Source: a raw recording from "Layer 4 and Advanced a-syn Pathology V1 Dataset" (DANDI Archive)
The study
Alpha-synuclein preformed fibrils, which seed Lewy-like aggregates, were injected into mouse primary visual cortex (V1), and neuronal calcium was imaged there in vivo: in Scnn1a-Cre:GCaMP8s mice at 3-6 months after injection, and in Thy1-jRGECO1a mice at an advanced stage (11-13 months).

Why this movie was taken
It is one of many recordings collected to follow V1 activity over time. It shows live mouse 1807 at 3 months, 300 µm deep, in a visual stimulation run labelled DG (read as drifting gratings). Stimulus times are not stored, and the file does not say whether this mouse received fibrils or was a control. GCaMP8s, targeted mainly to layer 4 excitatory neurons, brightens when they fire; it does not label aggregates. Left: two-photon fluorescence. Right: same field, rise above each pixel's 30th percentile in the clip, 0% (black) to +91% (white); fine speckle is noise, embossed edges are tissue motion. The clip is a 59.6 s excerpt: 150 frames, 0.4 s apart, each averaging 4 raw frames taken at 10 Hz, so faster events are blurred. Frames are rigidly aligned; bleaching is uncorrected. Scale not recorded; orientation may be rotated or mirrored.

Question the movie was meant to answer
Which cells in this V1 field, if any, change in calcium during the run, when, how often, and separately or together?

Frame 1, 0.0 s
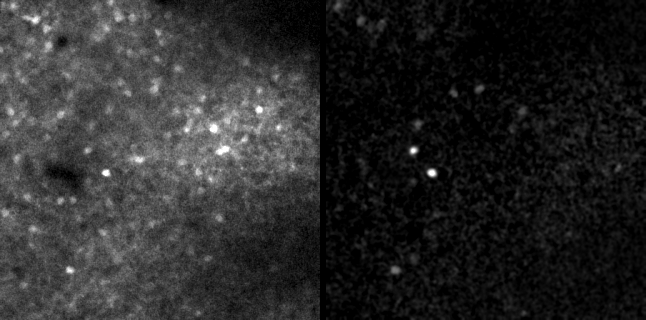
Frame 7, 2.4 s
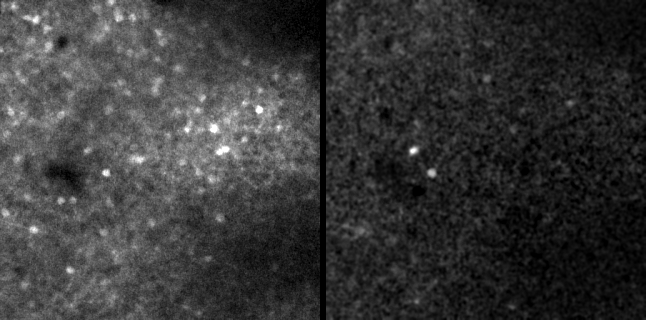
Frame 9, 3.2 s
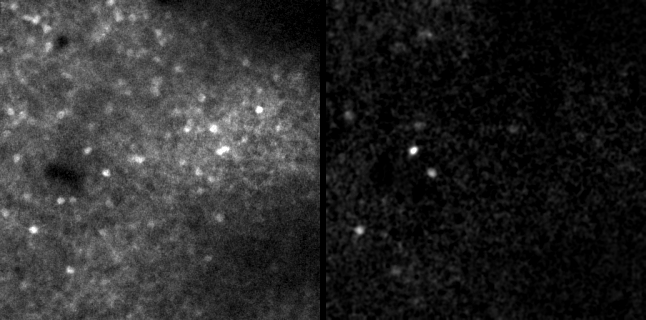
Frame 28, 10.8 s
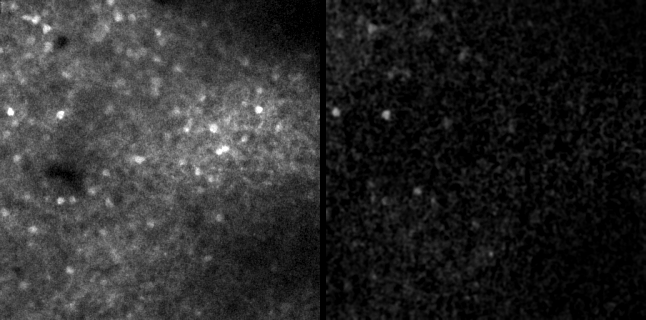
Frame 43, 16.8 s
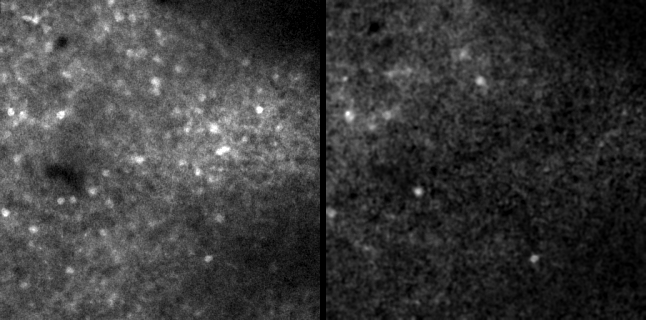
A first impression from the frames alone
Neighbouring neurons occupy nearly complementary firing epochs lasting many seconds. Read across the whole clip, the pair is active from 0 to about 9 s, silent until 35.6 s, active again to about 55 s, then fades. The edge neuron fills the spaces: faint from about 8.4 s, in bursts to about 34 s, silent through the pair's second episode, then the field's strongest from 56.4 s. The handovers near 9, 35 and 56 s leave little overlap. The notes describe each handover but not this alternation. Inference: different grating preferences, slow switching between assemblies, mutual suppression through inhibitory cells, or chance. Three handovers between hand-picked cells are weak evidence, and the epochs may be longer than single gratings.

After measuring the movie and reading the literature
One neuron fires while two neighbours are silent
In one minute of mouse visual cortex imaging, one neuron was active almost exactly when two neighbours were silent, but the pattern rests on about three handovers, may be chance among slowly changing cells, and its cause cannot be told from this recording.

What the recording cannot test comes first: stimulus times, running and injection status are not stored, so neither the cause nor any link to alpha-synuclein can be judged. A chance test also came out against the finding: traces randomised in phase but keeping the same slow spectrum give equally strong opposition (p=0.255).

What is seen is clear. Two neighbouring neurons are on until about 7 s, off until 35 s and on again until about 56 s. A third, beside the vessel gap, is on from about 5-8 s to 35 s and again from 55.6 s to the end. They overlap in 5 of 150 frames where 38 are expected and correlate at -0.74. Tissue texture, vessel and alignment do not change with the switch. Averaging cannot create episodes this long, but the excerpt shows only two cycles of a longer run.

Whether it exceeds chance is unsettled. Shifted traces, which keep burst shape, give p about 0.01; the phase test does not. The opposition is only slow: it falls to -0.15 when drift is removed. About three handovers carry it.

It is not purely private. Of 59 other cells, 8 side with the edge neuron and 6 with the pair, scattered over the field. But 45 do not join, and the remaining population does not return to two states. Three of 125 near pairs are strongly opposed, against 1 of 1,766 far pairs. That favours a local effect, but it was noticed afterwards, rests on four cells, disappears at looser thresholds and is absent from all five other movies. The edge neuron had nearly fallen silent before the pair jumped, so the pair's onset did not start its decline.

Comparable pairs are rare: 4 of 21 eligible pairs here, sharing four cells, and 1 of 351 in the other movies.

The favoured inference, at about even odds, is that these cells respond differently to a slow common drive from gratings, behavioural state or both; chance is the main rival. Neighbours with mixed preferences are established in mouse V1. The nearest paper opened shows V1 ensembles in which some cells switch off as others switch on; what remains new is one slow example. No source paper was found. The whole 150-s run, aligned to stimulus and running, would decide it. Interest is low.

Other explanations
1. Chance alignment of a few slow episodes, picked by eye (about 35%). FOR: phase-null p=0.255; no fast opposition; about three handovers; rare elsewhere. AGAINST: shift-null p about 0.01.

2. Local mutual suppression through inhibitory cells (about 12%). FOR: 3 of 125 pairs within 45 px are at or below -0.65, against 1 of 1,766 farther pairs (position permutation p=0.0007). This is post hoc, involves four cells, and vanishes at -0.5 (3 of 125, p=0.14) and for the most-negative 2% (4 vs 2.5, p=0.23). AGAINST: 0 of the 5 other movies has a near-pair excess at any threshold (lowest p=0.08); derivative correlation -0.05; E was already down to about 0.1 before the pair jumped, so the pair's onset did not start E's decline. Not excluded without perturbation.

3. Motion, focus or neuropil artefact (about 3%). AGAINST: stable texture, vessel and alignment; sign robust to neuropil coefficient.

4. Fibril pathology: untestable, injection status not recorded.

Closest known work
Nearest: PMC11015011 (opened, passages). V1 of awake mice under drifting gratings: ensembles contain co-active cells and others specifically inactivated. Same: some cells on while others are off. Differs: layer 2/3, known stimuli, change within about 0.4 s. Left as new: only an example in Scnn1a-targeted cells with episodes of about 20-27 s and unknown stimulus times.

PMC5766587 (opened, passages): anti-correlated ensembles at slow timescales in isolated mouse S1. Same: opposition mainly slow. Differs: slice, electrodes, sets separated by layer.

PMC5078743 (opened, passages): salt-and-pepper orientation preference in V1 layers 2/3 to 5. Same: neighbours may differ in preference. Differs: tuning under anaesthesia, not alternation.

PMC8376248 (opened, passages): V1 cells tuned to stimulus or inter-stimulus periods, or positively/negatively related to locomotion. Differs: no long alternation of neighbours in the passages read.

PMC8643497 (opened, passages): fibril-seeded mice, S1; pair correlations rise during whisking. Differs: area, no alternation in the passages read.

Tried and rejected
Motion/focus, neuropil and ROI size, clipping: none explains it. Fast opposition: absent, while the same filter still finds A-B +0.45. Clean two-state population: rejected. Stimulus period from onsets: none clear. Neighbour effect: post hoc in this movie only, not repeated in 5. My earlier statement that no neighbour excess exists was too broad and is withdrawn: it depends on threshold. The phase null did not support the shift nulls. Automatically chosen spots may include some neuropil.

